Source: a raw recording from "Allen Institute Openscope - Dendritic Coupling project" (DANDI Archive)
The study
Awake head-fixed mice, free to run on a wheel, watch Gabor-patch sequences and natural movies, whose learned patterns are violated in later sessions. Two depths of visual cortex are imaged at once to ask whether coupling between apical dendrites and cell bodies depends on how well visual input matches predictions.

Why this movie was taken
It is one excerpt of many recordings, not chosen for what it shows, and may be uneventful. Male mouse 631188, 137 days old (Rbp4-Cre;Camk2a-tTA;Ai93), posteromedial visual area; GCaMP6f in layer 5 pyramidal neurons brightens as calcium rises with activity. Left: nominal 15 µm, aimed at apical dendrites. Right: nominal 300 µm, aimed at cell bodies. A bright cell can ghost at the same spot in the other panel. Blank screen 0-9.9 s; then regular Gabor sequences without violations to 44.4 s (four 0.3 s images, then 0.3 s blank, every 1.5 s). Mean running speed is 0 until about 35 s, then 0-3 cm/s. 160 frames, about 0.28 s each (3 raw frames averaged, so single images are barely resolved); motion-corrected and denoised; fixed contrast set separately per panel, gamma 0.7. Scale not recorded; orientation uncertain.

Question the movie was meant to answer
Does activity in each plane change between blank screen and Gabor sequences, or with running, and do the two planes change together?

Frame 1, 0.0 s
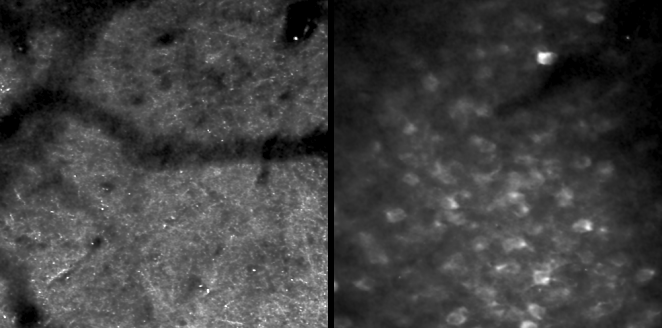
These are layer 5 pyramidal neurons in posteromedial visual cortex, each normally with a cell body deep in the cortex and an apical dendrite that climbs to branch into a tuft in layer 1. In general, bodies and basal dendrites receive much of the feedforward drive, while tufts receive feedback from higher areas and thalamus. Back-propagating spikes can carry somatic activity upward, and dendritic calcium spikes can carry tuft input down. The experiment asks whether prediction alters that coupling. GCaMP6f follows calcium, so it reports spiking only indirectly and over a few hundred milliseconds.

In the shallow plane, layer 1 appears as a dense mesh of fine processes and puncta, probably thin tuft branches and spines, with a few short dendrite lengths lying in plane. Branching blood vessels, which hold no indicator, cut through it. In the deep plane, many cell bodies appear as rings because GCaMP is largely kept out of the nucleus. One cell beside a dark, probably vascular, band far outshines the rest. It may be active or simply rich in indicator or resting calcium.

The screen is blank and the mouse is still, so this frame gives a resting reference; it cannot separate ongoing activity from baseline expression.

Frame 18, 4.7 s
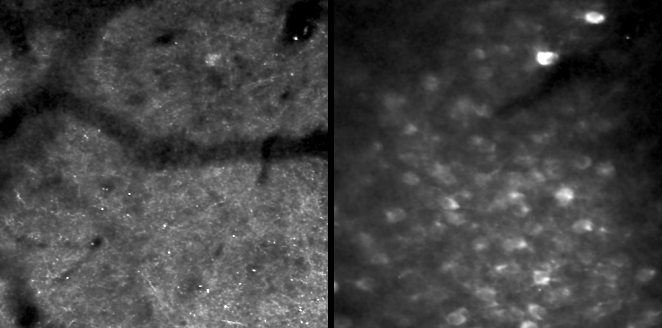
With the screen blank and the mouse still, a few layer 5 neurons fire spontaneously at different times while most stay near baseline. The cell beside the dark band dims over about 2 s, then flares by 4.7 s, so much of its initial brightness was activity, probably the tail of a burst. A cell deeper in the crowded part of the field bursts three times, peaking near 0.6, 1.7 and 2.5 s, and is near baseline by 3.6 s. Another, beyond the band, flares at 3.4 s and more strongly at 4.7 s, joined by a fourth. Fast rise and slower decay fit spike-driven calcium entry followed by clearance and GCaMP6f unbinding.

In layer 1, two neighbouring dendrite segments brighten together near 1.7 s and fade by 2.2 s, possibly branches of one tuft. A wider event follows at 2.5-2.8 s, when several separate segments light up around the crowded cell's position as it bursts for the third time. Back-propagating spikes or tuft input driving the soma would fit, but these segments stayed dark during its two earlier, similarly strong bursts, so the link is unproven. The new shallow patch at 4.7 s mirrors the flaring cell's position and is probably its ghost, not coupling.

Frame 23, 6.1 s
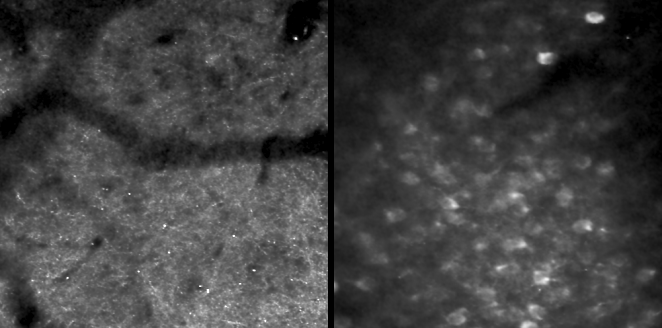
With the screen still blank and the mouse still, the spontaneous bursts wind down cell by cell, so calcium clearance dominates. The cell beside the dark band peaks around 5.0 s, then fades steadily, while the neuron beyond it stays bright longer and only clearly dims by 6.1 s, when its nucleus-sparing ring shows again. It probably fired for longer or took in more calcium. The active cell in the crowded region loses most of its signal between 5.0 and 5.3 s, as expected after a brief burst. Far from it, a dimmer soma in the sparse region near the band-side cell rises at 5.6-5.9 s and is already falling by 6.1 s, so firing remains staggered.

In layer 1, one dendrite segment at the field edge fades after 5.0 s. A curved dendrite and a short segment near it flash together at 5.3 s, are about half as bright at 5.6 s and are gone by 5.9 s. They may belong to one tuft. The deep soma roughly beneath the curved dendrite stays dim, so no visible body clearly matches them. The shallow patch fades with the band-side cell, and a fainter one appears at the other bright cell's position, strengthening the ghost reading.

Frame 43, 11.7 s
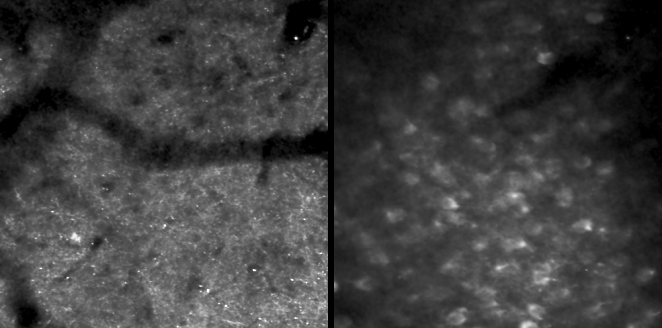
The Gabor sequences have begun, about 1.8 s before this frame, yet the layer 5 population shows no broad rise. Most somata stay near their blank-screen level, and diffuse signal slips by a few percent in the deep plane. The drive here may be weak or sparse, or any responses too brief or small to see.

Just before onset, the neuron beyond the dark band fires again. It dims by 7.0 s, flares near 8.1 s, then decays to a faint ring by 10.9 s, so bursting recurs without a stimulus. The band-side cell declines to a steady level that still exceeds its neighbours', suggesting high indicator content or resting calcium on top of its bursts.

In layer 1, a branched dendrite lights up at 8.9 s and is dark by 9.8 s. A compact cluster near a small vessel, almost silent through the blank, flashes at 10.3 s, dims and flashes again at 11.5-11.7 s. Neither sits over a bright soma, so ghosting is unlikely. The cluster, probably a local tuft branch, has now fired during each of the first two sequences, 0.2-0.4 s after or near their starts, so it could be visually driven. Spontaneous events like the branched dendrite's keep two occurrences inconclusive.

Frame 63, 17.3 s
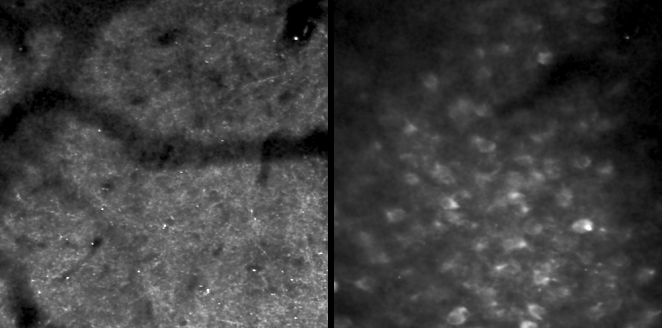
Layer 5 activity stays sparse and staggered through about five Gabor sequences, with single neurons firing rather than the population rising together. Around 12.3-12.6 s, one cell at the edge of the crowded region and another within it brighten, then largely fade by 13.7 s, as expected for brief bursts. A soma in the field corner flashes at 14.2 s. The neuron beside a small bright punctum shows a slight transient at 15.1 s, returns to baseline, then flares by 17.3 s, so these are separate bursts. Visual drive could contribute, but no soma shows a clear response repeating with the sequence.

In layer 1, the compact dendritic cluster is dim by 12.6 s and silent in the third sequence, then flashes again at 15.1 s and faintly at 16.2 s. It has thus fired in four of the first five sequences but hardly at all in the blank, which keeps a visual response possible, though an unreliable one. A short row of puncta brightens faintly with the edge cell at 12.3 s, and a punctum brightens with the corner soma at 14.2 s. Each lies too far from its soma to be a ghost, so they are candidate parts of the same neurons. A small shallow brightening over the soma flaring at 17.3 s could be its ghost.

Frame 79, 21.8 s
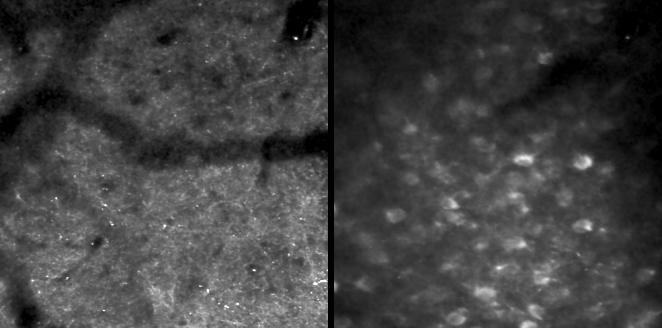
Layer 5 firing remains sparse, but three separated somata now brighten together at 21.8 s, the closest thing yet to a coordinated event. Shared input is possible, though chance overlap is not excluded. One of them, a ring-shaped cell, also flares from 18.7 s and fades by about 20.4 s. By the nominal timing, both flares begin in the blank that ends a Gabor sequence, but the cell stays dim at the same phase around 20.4 s. It is therefore at most an unreliable visual response. The soma that flared at 17.3 s declines over 2-3 s as calcium clears, while other cells brighten only briefly around 18.2-18.7 s. Among these, the corner soma fires at 18.7 s together with the same distant layer 1 punctum as at 14.2 s, a second match.

In layer 1, a branched dendrite at the field edge begins to glow by 20.4 s, is clearly lit from 20.7 s and holds a near-constant level through 21.8 s. It starts before the somatic trio flares, so that joint event did not trigger it. Sustained local calcium entry or repeated back-propagating spikes could keep it bright, and its soma may lie outside the field. At 21.8 s fine branches over and beside one of the trio also brighten; part of this may be ghosting.

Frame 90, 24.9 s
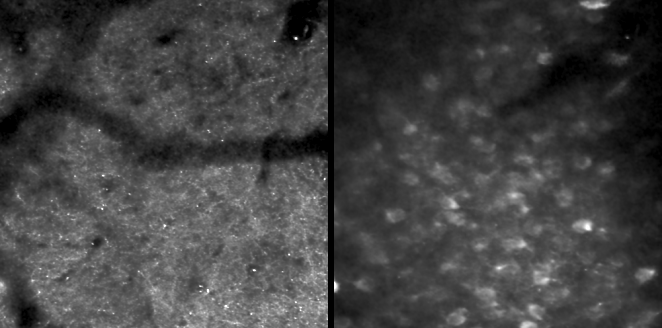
The three-soma event ends quickly and another group of layer 5 neurons becomes active, so activity passes between small, changing subsets. The original trio peaks at 22.1 s and is fading towards baseline by 22.9 s, consistent with a brief burst followed by clearance. None of its cells flares again as the next sequences end, which weakens phase-locked visual drive.

At 22.6-22.9 s a crowded-region cell flashes for under a second, while a soma at the field edge brightens by 22.6 s. That edge soma dims, jumps again at 24.0 s and is still bright at 24.9 s, so repeated firing sustains it. After a lull elsewhere, a different edge soma starts rising by 24.3 s. By 24.9 s it is joined by the cell beside the small punctum, a soma at the opposite edge from the sustained one, and, slightly earlier, a soma beyond the dark band with a thin process nearby, possibly its dendrite. The mouse is still, so shared input would not come from running.

In layer 1, the branched dendrite has largely faded by 22.3 s, before the trio, and the fine branches over one trio cell fade with it by 22.6 s. A lasting shallow edge patch mirrors the sustained soma and follows both its rises, so it is probably its ghost.

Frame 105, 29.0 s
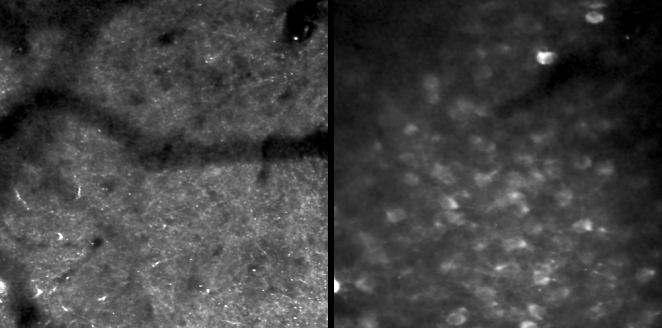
Layer 5 activity passes from the fading subset to a new one, and layer 1 shows another scattered dendritic event. The soma beyond the dark band fades by 25.4 s with the nearby process, and the punctum-side cell also declines. After a quieter stretch, the band-side cell flares at 28.5 s together with the ring-shaped neuron beyond the band, the same two that were bright together at 5.0 s with the screen blank. Both remain bright at 29.0 s. Two edge somata that fired together at 24.9 s also re-brighten briefly at 28.2-28.5 s. Shared input to each pair is possible, but two coincidences can arise by chance.

In layer 1, separate dendrite segments across one corner start to light at 28.8 s and are brightest at 29.0 s, too scattered and thin for one somatic ghost. They are probably branches of one or a few tufts. The sustained edge soma noted earlier begins to rise again in the same frame, making it a candidate source, but the order of body and dendrites is unresolved. These segments stayed dark during its bursts at 22.6 and 24.0 s; if it is the parent, its tuft was engaged only by this larger burst. The patch mirroring the band-side cell is again probably a ghost. The mouse is still, so running cannot explain this.

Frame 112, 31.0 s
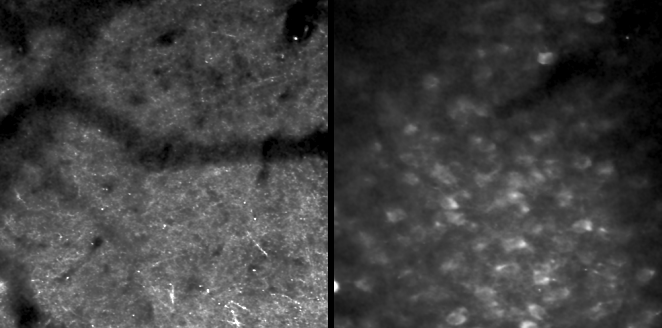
Layer 1 activity moves from one group of dendrites to another while the deep somata mostly quieten, so the two planes are not rising and falling together here. The corner dendrites stay bright at 29.3 s, largely fade by 29.6 s and leave only a faint segment. The candidate edge soma stays bright longer; faster calcium clearance in thin branches could explain this, so the link remains unproven.

In the deep plane, the ring-shaped soma fades within about a second and the band-side cell more slowly. The small punctum flashes at 29.6 s with little change in the soma beside it, so it is probably a process of another neuron. A soma low in the crowded region brightens briefly around 30.4 s.

At 31.0 s, several thin dendrites light up in a different part of layer 1. That soma lies roughly beneath them but had already dimmed by 30.7 s, making its burst an unlikely trigger. Local dendritic calcium entry or firing by somata outside the imaged plane or field could be responsible. The two dendritic events fall at different nominal sequence phases, arguing against a shared phase-locked drive.

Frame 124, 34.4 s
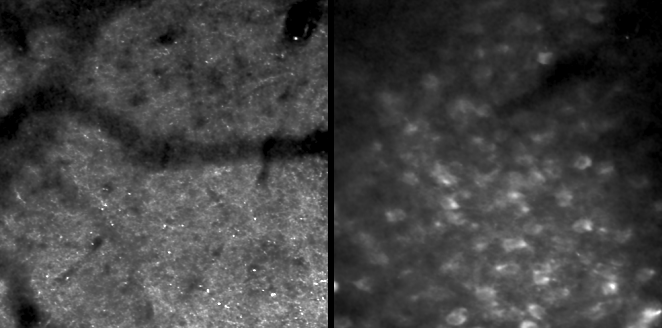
Layer 5 keeps passing activity between small sets of somata, while the layer 1 dendritic event ends without spreading. Most of its thin segments are back in the background mesh by 31.6 s, suggesting a brief calcium entry rather than a sustained plateau. One row of puncta instead peaks at 31.6 s, as the soma beyond the small punctum flares and then fades by 32.1 s. This row also rose with that soma at 12.3 s, and it lies about four soma widths away, too far for a ghost. They may be body and tuft of one neuron.

The ring-shaped soma of 18.7 and 21.8 s brightens at 32.4 s, dips at 33.2 s, recovers at 33.8 s and fades by 34.4 s, probably two bursts with partial clearance between them. All four of its flares so far begin close to a nominal sequence boundary, which fits a response to the sequence's end or restart, but it skips most boundaries. A soma low in the field flashes strongly at 33.0 s. By 34.4 s, a compact soma just beside it and one at the field corner flare together.

The corner soma again brightens with its distant punctum, a third match. The branched edge dendrite of 20.7-21.8 s relights at 33.8-34.4 s, starting before the corner soma. This precedes the reported running, so a link to arousal or movement preparation is only a possibility.

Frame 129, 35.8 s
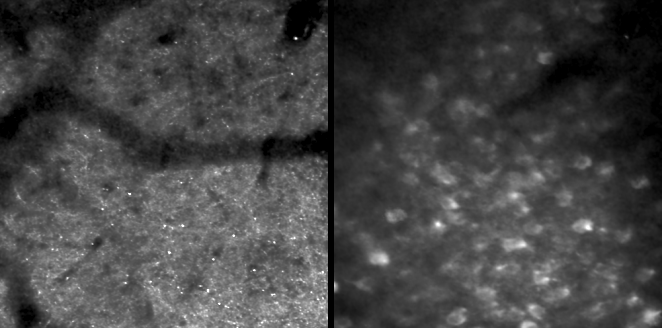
As the mouse starts to run, around 35 s, layer 5 activity becomes more frequent but still passes between small sets of somata instead of rising across the population. The compact soma that flared at 34.4 s has dimmed by 34.6 s and its corner partner fades more gradually, so their burst does not persist into running.

At 34.9 s three separated somata brighten. One fades almost at once. The soma beyond the small punctum, toward the opposite edge of the field, lasts to 35.2 s, when the third, in the crowded region, peaks before losing most of its signal by 35.8 s, as expected after a short burst. By then an edge soma and a small punctum, perhaps a process, flare while two distant somata brighten more modestly.

In layer 1, the row of puncta linked to the soma beyond the punctum lights with it at 34.9 s, a third match and the strongest, and a second short segment joins. Repeated pairing makes one neuron, or a shared input, more likely than chance. Diffuse signal also climbs a few percent in both planes to 35.8 s, perhaps from neuropil activity. Arousal could explain the busier cells, but the rise starts slightly before the reported running, and similar diffuse swings occurred at rest.

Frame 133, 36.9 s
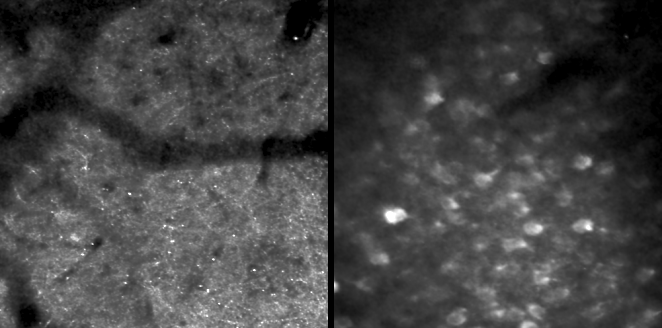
Layer 5 now produces its broadest joint event so far, with about six scattered somata brightening together by 36.9 s, while most neighbours stay near baseline. The soma bordering the sparse region and one bearing a short process are already rising at 36.6 s. A ring-shaped cell, creeping up since about 35.5 s, then jumps sharply, its centre filling in as strong calcium entry swamps the nucleus-sparing look. Meanwhile the earlier edge soma and punctum fade, so active membership changes again.

In layer 1, a branched dendrite lights up most clearly at 36.9 s with no comparably bright soma beneath it, so this is probably real tuft activity. The diffuse patch over the flaring ring cell is probably its ghost. The compact cluster that flashed in the first Gabor sequences fires again beside it, from 36.6 s. It leads the ring cell's jump by a frame, but its earlier flashes came while that cell was silent, so they need not be one neuron.

Both planes are thus active together soon after slow running begins. Arousal is plausible, but the nominal sequence boundary also falls here, and one event cannot separate them.

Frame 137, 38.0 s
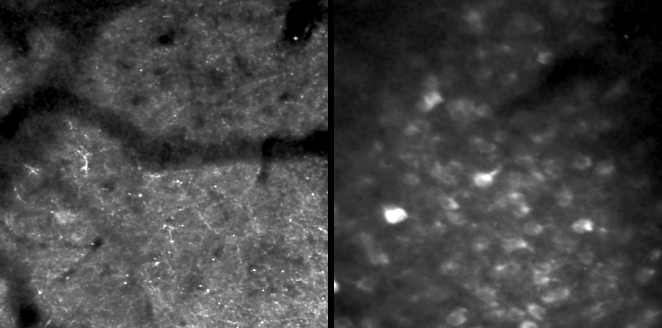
The broad joint event narrows to a few layer 5 neurons, and these then fire again while layer 1 dendrites re-brighten. Two of the six somata lose most of their signal by 37.4 s, consistent with brief bursts. The ring cell, the process-bearing soma and the one bordering the sparse region all dip at 37.4-37.7 s, then recover together; by 38.0 s the process-bearing soma and its process are much brighter than before. The punctum-side soma fades only modestly. Neighbouring cells hold steady, which argues against a focus shift caused by running.

In layer 1, the branched dendrite dims slightly near 37.4 s and is much brighter at 38.0 s, with other thin segments lighting up nearby and farther away. This parallel second rise suggests shared input or back-propagating spikes, but again no bright soma lies beneath the main branches, and three somata share the same timing. A small streak above the process-bearing soma could be its ghost. Running may contribute, but activation remains selective. The dendrites are still climbing at 38.0 s, so their peak relative to the next sequence boundary is not yet known.

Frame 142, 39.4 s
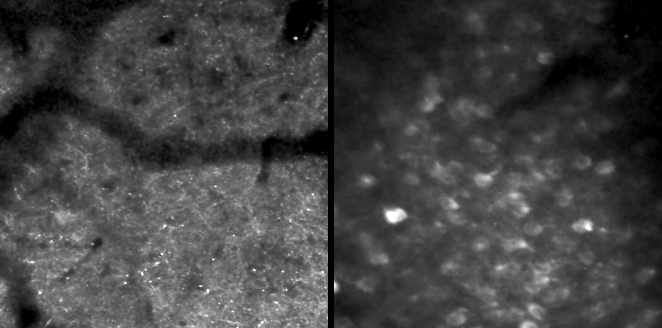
A widespread calcium event sweeps through layer 1 dendrites while three deep neurons are at or near their brightest, one of the best-timed matches between planes so far. At 38.3 s the branched dendrite peaks, and thin segments light up on both sides of the large vessel. In the same frame the ring cell strengthens and a short process appears beside it. This cell and the branched dendrite were also active together at 36.9 s, so it is a candidate source through back-propagating spikes. The process-bearing soma and the one bordering the sparse region share both events, however, and are equally good candidates. Dendritic spikes driving a soma, or shared input to different neurons, would look similar.

Most thin segments fade by 38.5-38.8 s and the branched dendrite by 38.8-39.1 s, but the ring cell only dims clearly by 39.4 s, probably through slower calcium clearance. Other somata flash briefly around 38.5-38.8 s, and a small one rises by 39.1 s.

At 39.4 s a thin streak near the field edge flashes and a separate patch of puncta begins to brighten. Both dendritic peaks so far, 36.9 and 38.3 s, fall near nominal sequence boundaries, so sequence timing remains possible alongside running.

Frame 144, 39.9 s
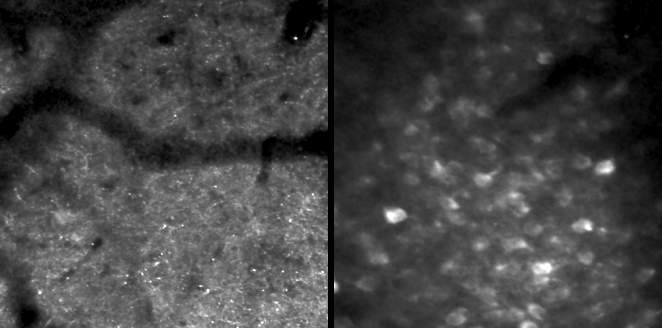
Layer 5 hands activity to new neurons while layer 1 returns to small local events, so the close match between planes at 38.3 s does not carry over. A soma at the margin of the crowded region, just below the dark band, flares by 39.7 s and stays bright. A second, low in the crowded region, jumps from near baseline between 39.7 and 39.9 s, its centre filling in, as expected for a strong burst. Another soma at the opposite side of the crowd brightens more modestly.

The small soma that rose at 39.1 s is already near background by 39.7 s, and one farther up fades by 39.9 s. The ring cell keeps dimming, and the punctum-side cell is steady, so firing remains cell-specific.

In layer 1, the streak near the edge is gone, and the patch of puncta peaks at 39.7 s and is fading by 39.9 s. It begins before the newest somata jump and lies away from them, so their bursts did not obviously trigger it. It is far smaller than the 38.3 s event. By nominal timing another sequence boundary falls near 39.9 s, so the absence of a widespread repeat so far weakens sequence timing as the cause of the two earlier dendritic peaks. Running alone evidently does not sustain them either.

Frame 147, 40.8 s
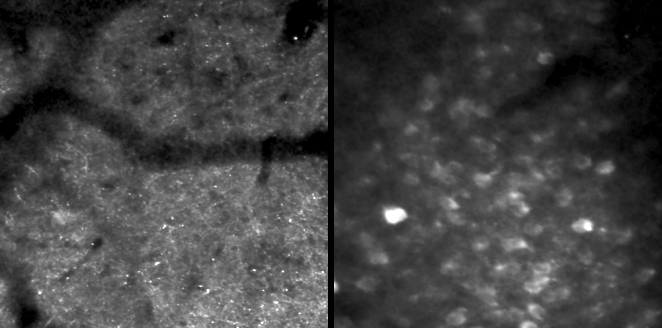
Layer 5 firing narrows again: the newest bursts end within a second while the ring cell fires once more. The soma low in the crowded region loses much of its signal by 40.2 s, and its nucleus-sparing ring reappears as calcium clears. The neuron below the dark band also fades, and a soma directly adjoining the crowded-region cell brightens by 40.8 s. The ring cell starts to rise at 40.2 s and climbs through 40.8 s, suggesting continued firing. The punctum-side cell strengthens modestly with it, so these two may share input.

In layer 1, the compact cluster near the ring cell's ghost starts to brighten at 39.9 s, flashes at 40.2 s and fades by 40.8 s. As at 36.6 s, it begins about one frame before the ring cell. Tuft input preceding somatic firing is possible, but the cluster also fired at 10-15 s while that cell was silent, so a different parent neuron with common drive fits as well. Within the ghost itself a short dendrite segment brightens by 40.8 s. The branched dendrite stays dark through this burst, which weakens the ring cell as its parent.

No widespread dendritic event follows the nominal sequence boundary near 39.9 s, further weakening sequence timing as their cause.

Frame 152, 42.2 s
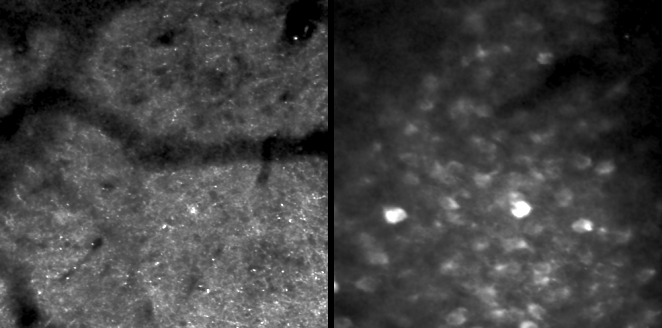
A neuron in the crowded region now produces one of the strongest bursts in this stretch, while activity elsewhere in layer 5 mostly subsides. It stays near baseline to 41.6 s, rises by 41.9 s and fills in completely by 42.2 s. This stepwise climb suggests continued firing, with each new calcium load adding to the last. The ring cell only dims slowly, and the punctum-side cell weakens modestly. The soma just beyond the punctum flares at 41.1 s and has mostly faded by 41.6 s, while the soma adjoining the crowded-region cell loses its signal between 41.1 and 41.6 s, both consistent with brief bursts.

In layer 1, the row of puncta linked to the soma beyond the punctum lights with it at 41.1 s, their fourth match, so the pairing holds across rest and running. The short segment within the ring cell's ghost fades by about 41.6 s while that cell stays bright. Faster dendritic clearance or a different parent neuron would fit. The patch appearing at 42.2 s nearly overlies the new burst, so it may be a ghost, although its punctate texture leaves dendritic activity possible. Neither plane rises broadly despite continued Gabor sequences. Mean running speed is zero from about 40 to 42.2 s, so the lull may also reflect a pause.

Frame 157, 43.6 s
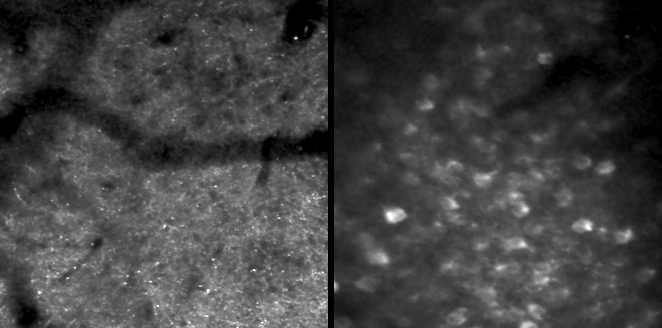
A brief burst low in the crowded region now coincides with dendritic activity in layer 1, giving a close spatial and temporal match between planes. At 42.5 s the soma flares and thin branches light up almost directly above it. Their slender, branched shape argues against a simple ghost. The branches largely fade by 42.7 s, while the soma is still bright and largely clears by 43.0 s. Back-propagating spikes with faster dendritic clearance would fit, but both rise within one frame. When a soma at this place fired in the trio at 22.1 s, differently shaped branches lit above it, so shared identity stays unresolved. Puncta elsewhere in layer 1 also flash at 42.5 s.

The strongly bursting crowded-region cell largely clears by about 43.0 s, its nucleus-sparing ring returning. The shallow patch over it fades in step, favouring a ghost. The ring cell dims only slowly.

By 43.3 s two distant somata brighten, and by 43.6 s the soma beyond the punctum fires again. Its linked row of puncta rises only faintly this time, from 43.3 s, so the size of the dendritic signal varies from burst to burst. The nominal boundary near 42.9 s triggers no broad response despite slow running.

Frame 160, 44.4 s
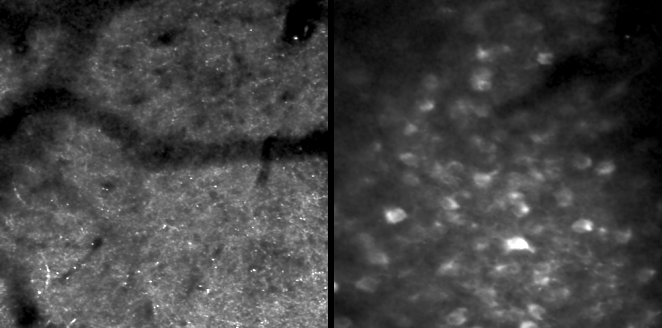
Layer 5 activity still passes between single neurons as the Gabor block ends, and layer 1 activates without an obvious somatic partner. At 43.9 s a soma bordering the sparse side of the crowd and another in the sparse region flare, while the soma beyond the punctum fades. By 44.1 s a crowded-region soma fills in with its short process and stays bright, probably from a strong burst. The two earlier cells dim by 44.4 s as a ring-shaped soma near one of them brightens.

In layer 1, a curved dendrite and a short segment at the adjoining edge light up only at 44.4 s. The same pair flashed together at 5.3 s, with the screen blank and the mouse still, so they probably belong to one tuft and need neither Gabors nor running. The soma roughly beneath them had dimmed by 44.1 s and was silent at 5.3 s, so it is an unlikely parent. In V1 almost all tuft events also appear in the soma (PMC6974354), which favours a parent outside the imaged plane or field.

Overall, Gabor onset caused no broad rise in either plane. Somatic bursts were roughly three times as frequent after running began, but the single late running period leaves its effect unresolved. Repeated matches such as the soma beyond the punctum and its puncta show that some bodies and dendrites do fire together.

